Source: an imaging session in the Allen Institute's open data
# An apparent startle fires the least visual cells of visual cortex

Four times in 73 minutes, the shallowest neurons imaged in a mouse's visual cortex burst together, and each time the mouse seemed to start. Its eye flicked, its pupil flared and, on three occasions, the wheel under it twitched backwards. In the two strongest bursts, three quarters of these neurons fired within about a tenth of a second. The presumed input layer of primary visual cortex did not join in.

These top cells were the poorest in the recording at reporting what was on the screen, and ordinary movements usually made them quieter. They look like a sheet of neurons with a high threshold and a strong input from outside vision. That interpretation rests on a few unplanned events in one animal. The rest of the session gives it context, and also shows how much of this circuit's activity happens between stimuli.

## The circuit and the experiment

Signals from the eye pass through the thalamus and enter primary visual cortex (V1) mainly in layer 4. They spread up to layers 2 and 3 and down to layer 5, and on to higher areas such as the lateromedial area (LM). Inputs from other cortical areas and from higher-order thalamus end densely in layer 1, just above the shallowest cells of layer 2.

The mouse was a five-month-old female carrying the fast calcium indicator jGCaMP8s, confined to cell bodies, in excitatory and inhibitory neurons alike. Two-photon imaging followed 2,162 neurons about 9.5 times a second, at four depths in each of V1 and LM. Both sites viewed the same part of the screen. The two "top planes", at 75 and 67 µm, held 349 cells. That is too many for layer 1 alone, so they probably graze the top of layer 2. The other planes lay near 200, 320 and 410 µm, roughly layers 2/3, 4 and upper 5. Activity is given as fluorescence in percent above each cell's baseline.

The mouse had no task and no reward. Striped gratings appeared for 0.37 s, separated by 0.33 s of grey. In a 27-minute oddball series, one drifting grating, the standard, filled 94% of the slots. The rest were deviants: a grating turned by 45° or 90°, a static grating, or an omission, 35 of each. Control series before and after mixed 14 drift directions, the static grating and omissions at random. Later came gratings without gaps, the standard with irregular gaps, continuous motion, a repeated noise film and small patches for mapping receptive fields. The mouse ran for only 3% of the first 51 minutes.

## A startle recruits the top sheet and skips V1's presumed input layer

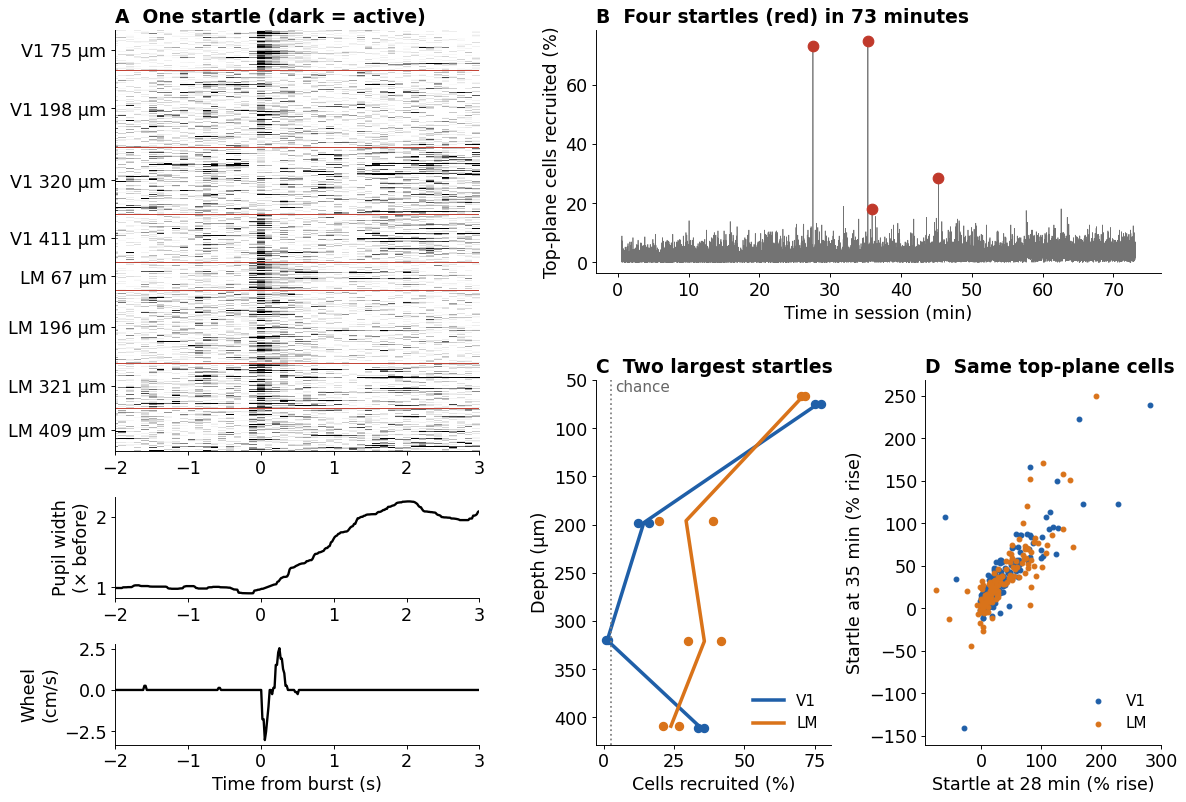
A cell counts as recruited when its rise in activity is among the largest 2.5% of its own session. The four startles recruited 73%, 75%, 28% and 18% of top-plane cells. No other moment exceeded 19%, so the smallest stands out by which cells fired, not how many. Larger bursts went with larger dilations: pupil width grew 2.2-, 2.3-, 1.6- and 1.4-fold, peaking about two seconds later. The three larger bursts had begun by the time the wheel moved, with a lead of up to about 0.1 s. The eye moved too nearly at the same time to say which came first.

The two large bursts had a sharp depth profile. Going down through V1 they recruited 76%, 14%, 1% and 35% of cells, so presumed layer 4 stayed at chance between two responsive tiers. LM was involved throughout, at 71%, 29%, 36% and 24%. Quiet cells count as recruited more easily, and the strongly visual cells of LM's 321 µm plane gave as large an average signal as the top sheet. That plane had larger cell bodies than the matching V1 plane and may already belong to layer 5.

The same cells answered each time. Across top-plane neurons, response sizes in the two large bursts, eight minutes apart, correlated at 0.82. The two small bursts matched the largest at 0.67 and 0.69, whereas no other moment exceeded 0.55. Of the cells recruited in a small burst, 97–98% also joined both large ones, against 66% of top-plane cells overall. The sheet appears to have a fixed order of recruitment.

A jolt of the brain could fake such a signal, but the details argue against it. Top-plane cell bodies brightened by 25–29% while the surrounding tissue brightened by 8%. Fewer than 1% of these cells clearly dimmed, and the signal decayed like an ordinary calcium transient. Running at up to about 40 cm/s never recruited more than 13%.

The startles were recognised from their bursts, and behaviour alone would not have singled them out. Across 279 other eye movements recruitment never exceeded 12%, and across 26 other abrupt dilations it never exceeded 17%. Six other moments combined a backward twitch, an eye movement and a dilation, once of 2.3-fold, yet recruited at most 7%. Nor does the screen explain the bursts. One large burst closely followed a 45° deviant, but 138 other deviants recruited at most 10%. The other began just as a static grating appeared, and both small bursts came while the screen was grey.

The trigger is unknown. My guess is a sudden noise, acting through inputs to layer 1 that reach the dendrites of layers 2 and 5 and largely miss layer 4. Auditory cortex is known to send V1 a signal dominated by loud onsets (Deneux et al., eLife 2019). Other work attributes much sound-evoked activity in V1 to the change in state and movement that a sound provokes (Bimbard et al., Nature Neuroscience 2023). An abrupt awakening is also possible, since both large bursts began with the pupil in the smallest 5% of its range.

## The top sheet says little about the screen

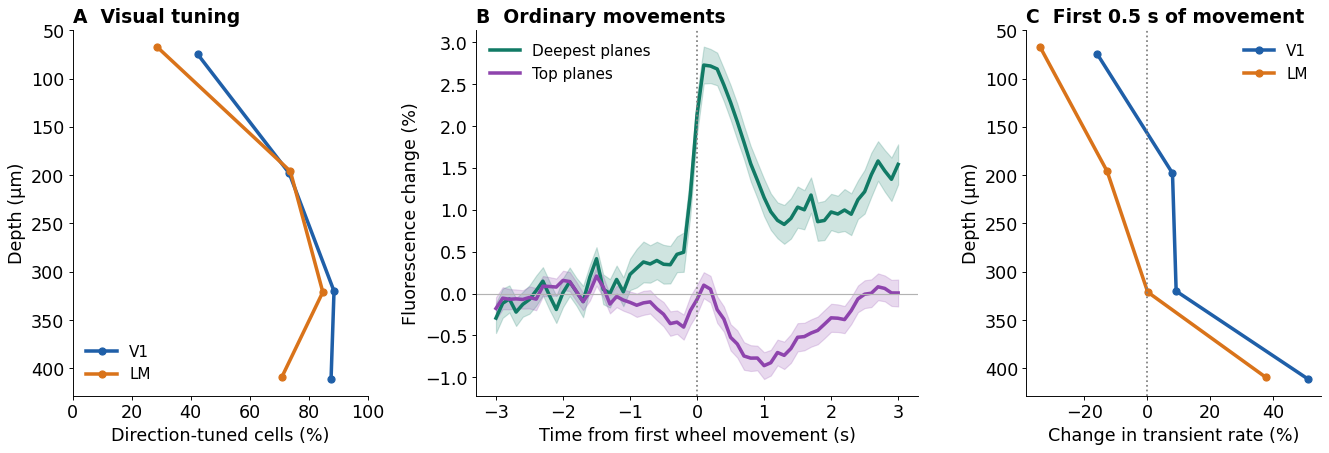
Only 37% of top-plane cells distinguished among drift directions, against 79% of deeper cells. Receptive fields could be mapped in 17% against 51%, and the film evoked repeatable activity in 56% against 88%. From 140 top-plane cells, the direction of a single grating could be identified on 38% of held-out trials in V1 and 27% in LM. The same number of cells from any deeper plane gave 69–81%, where chance is 7%. Top cells were dimmer, but poor imaging explains little of the gap. Among equally cleanly imaged cells, 50% at the top distinguished directions, against 84% deeper.

Large events were sparse everywhere. The median cell produced about three clear calcium transients a minute, and the median top-plane cell two. A transient typically fell to half its height in about 0.1 s. At any instant, about 4.5% of all cells stood clearly above their noise.

Weak visual responses did not mean weak startle responses. Of 109 top-plane cells that failed all three visual tests, 72% joined both large bursts, as did 64% of their visually responsive neighbours. Cells that would be written off as unresponsive could still be driven. Visual responsiveness is known to nearly double between superficial layer 2 and layer 4 of mouse V1 (O'Herron et al., eNeuro 2020). This session finds the same gradient in LM. One possible reason is that the top cells give more weight to long-range inputs than to the visual drive from below.

## Ordinary movement excites the bottom and quiets the top

The mouse moved the wheel 134 other times after at least four seconds of stillness. Most were fidgets, and 21 became runs. Like a startle, these movements excited the deepest planes, but they had the opposite effect at the top. In the first half second, 43% of cells in the deepest planes became more active and 9% less. Their rate of transients rose by 51% in V1 and 38% in LM. In the top planes it fell by 16% in V1 and 34% in LM. By one second, 43% of top-plane cells were suppressed and 6% excited, and the planes near 200 µm had also dipped. A change in the rate of sharp transients is hard to explain by a shift in focus.

The deep cells rose steeply from about 0.1 s before the wheel turned, with only a faint drift before that. A lead of one imaging frame suggests that they receive word of a movement as it is launched. It gives no evidence that they plan it. The pupil followed, widening by about 16% over two seconds.

A similar split appeared when the mouse was not running. In the deepest V1 plane, 63% of cells grew more active as the pupil widened and 5% grew less active. In the top LM plane the figures were 11% and 43%. The top V1 plane was mixed, at 14% and 19%.

The likely mechanism is that motor and arousal signals excite deep cells while recruiting inhibition near the surface. The suppression was not a fixed rule, however. It held throughout the flashed gratings but vanished during the continuous stimuli of the last 22 minutes, when sustained running raised mean activity in every plane.

## Drifting gratings suppress more cells than they excite

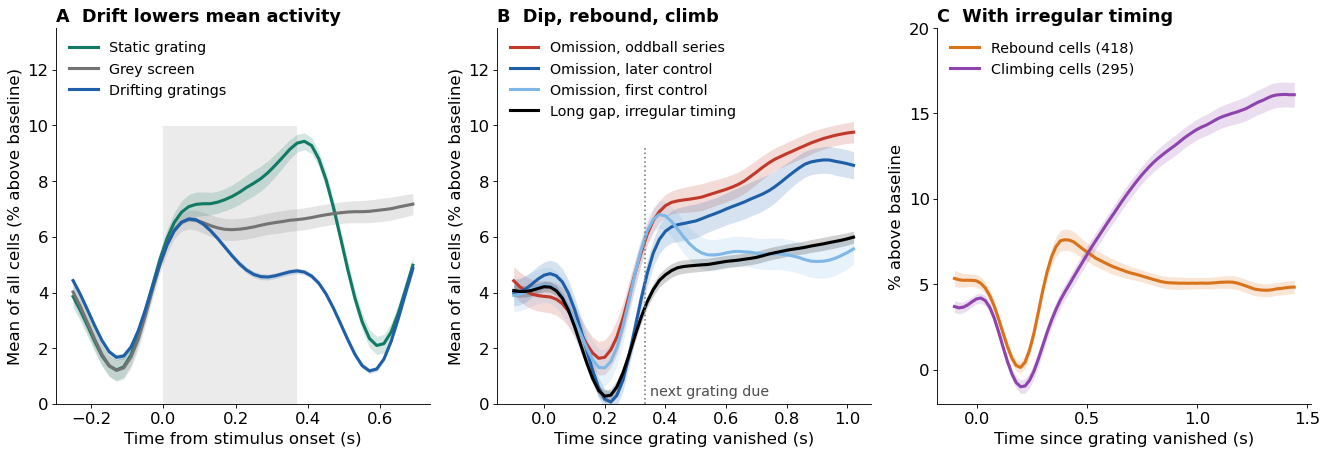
In the control series, a given drift direction raised activity in 11% of cells and lowered it in 36%, compared with leaving the screen grey. Mean activity was 4.8% during drifting gratings and 6.5% during grey. The difference was smaller in the first control than in the later one, and held when running was excluded. It was nearly absent from V1's top and deepest planes. The rate of sharp transients changed much less, falling by only 4%. A drifting grating therefore concentrated activity in a tuned minority without adding to the total. Inhibition recruited by motion across the whole screen is the probable cause. The grey here was a short pause in a stream of gratings, so it need not equal a rested baseline.

The static grating was the exception. It raised mean activity to 7.8%, above every drift direction, and evoked 46% more transients than grey. It was the best of the 15 gratings in both control series for 17% of cells, whereas no drift direction achieved this for more than 3%. About half of those cells rose clearly above their level on grey, while the rest may merely have been suppressed less. A large response to a static grating needs no violated expectation of a particular stimulus, because it appeared in random sequences too. These cells may simply prefer slow patterns. They may also have been adapted to drift, since static gratings were rare in every series of flashed gratings.

## A vanishing grating leaves a dip and then a rebound

The quietest moment of each cycle came 0.2 s after a grating disappeared. At that point 61% of cells were below the level they would later reach on the same grey screen, and 7% were above it. Transients were 60% rarer. The dip appeared in all eight planes and was larger in cell bodies than in the tissue around them.

Activity then sprang back. A group of 418 cells, 19% of the total, overshot to a peak 0.4 s after the grating ended. The next grating was due at 0.33 s, so the population seemed to anticipate each stimulus, or to answer it impossibly fast. But the peak came when the grating was omitted, and it was already present in the first control series. It stayed at 0.38–0.41 s whether the gaps were regular, irregular, or rare blanks in an unbroken stream. Its timing follows the end of the previous stimulus. True selectivity for the new grating emerged about 0.1 s after its onset.

A plausible mechanism is a wave of inhibition in thalamus or cortex, followed by rebound firing. Familiar stimuli are known to set off oscillations near 5 Hz in mouse V1 (Gao et al., Journal of Neuroscience 2021), and this may be a single, slower cycle of something related. A timer learned in earlier sessions cannot be excluded.

## Omissions uncover a slow climb

If the grey continued, a separate 295 cells, 14% of the total, kept climbing. During long gaps in the irregular series they rose from 4.5% at 0.4 s to 16% at 1.4 s, with no step at the moment a grating used to be due. They were most common in the two deeper planes of each area, where they made up about a fifth of cells. The next grating cut the climb short. Much of what looks like a response to a missing stimulus is therefore activity that every grating normally interrupts.

Context did affect its size. Late in an omission, the population averaged 9.2% in the oddball series and 8.4% in the later control. At the same delay it averaged only 5.6% with irregular timing, and 5.3% in the first control. The climb was thus strongest after many minutes of steady rhythm, and hardly depended on knowing which grating would come. The difference remained at matched pupil sizes, and could reflect a learned expectation of timing. It could equally reflect slow adaptation, since the series came in a fixed order and gratings filled half of the regular series but under a third of the irregular one.

Recovery from stimulus-driven inhibition is the simplest mechanism. VIP interneurons are known to ramp up during omissions of familiar images (Garrett et al., eLife 2020), and some climbing cells may be of that type. Electrical recordings have likewise found ramps that run through an omission without interruption (Nitzan and Buzsáki, Science Advances 2025).

## Rare turned gratings boost their own cells and the top sheet

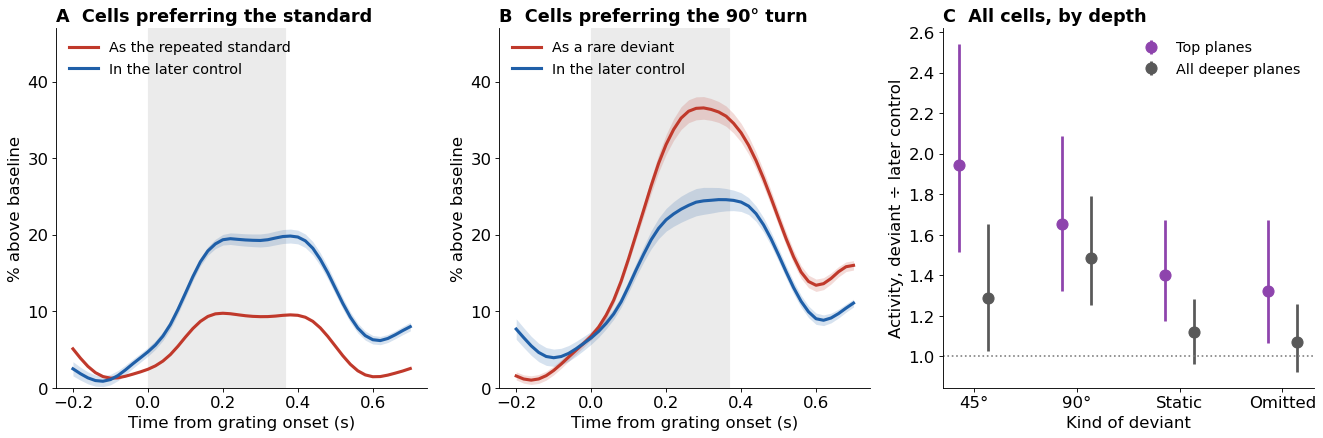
Cells that preferred the standard, identified in a separate series, were half as active when it was repeated as when it appeared in the later control. Cells that preferred a deviant gained. Their activity rose 1.40-fold for the 90° turn (95% interval 1.24–1.59) and 1.19-fold for the 45° turn (1.06–1.36). The 1.10-fold gain for the static grating was uncertain. Against the first control, the loss was smaller and the gains larger. The gains for turned gratings survived allowing for pupil size, eye position and time, and deviants did not reliably dilate the pupil.

There was little sign of a general-purpose surprise cell. Of 385 cells boosted by at least one deviant, 294 were detectably boosted by just one kind and only two by all four, although 35 trials miss many weak effects. The two turns did share cells: 46% of those boosted by 45° were also boosted by 90°, against 9% of all cells. The response to a turned grating was 23% larger when it had been absent for over 45 s than for under 15 s. That fits slow recovery from adaptation in the cells tuned to it. Longer absences also meant longer runs of standards, so a growing expectation fits as well.

The top sheet's mean activity rose 1.95-fold for the 45° turn and 1.65-fold for 90°, while its response to the standard was unchanged. The deeper planes together gave 1.29 and 1.49, reliably less only for 45°. The top sheet was also 1.40 times as active for the static grating and 1.32 times for omissions, against 1.12 and 1.07 deeper. Over half of those two gains, however, traced to activity that was already higher before the deviant could be seen, and the remainder was uncertain. In absolute terms the increments were similar across depths, so the top sheet stands out mainly because it has so little routine response. Electrical recordings place the extra response to deviants in layer 2/3 (Gallimore et al., bioRxiv 2023), whereas here the 90° turn boosted every depth.

## What this adds up to

In this mouse, depth sorted neurons by what could drive them, in broadly the same way in V1 and LM. The middle and deep planes carried a precise account of the gratings, and the deepest also announced ordinary movements. The top sheet was weakly driven by gratings, tended to quieten when the mouse fidgeted, responded somewhat more to rare turned gratings and twice fired almost as one during an apparent startle. My guess is that it serves to broadcast interruptions. Delivering controlled sounds while imaging identified cell types at the border of layers 1 and 2 would test that directly.

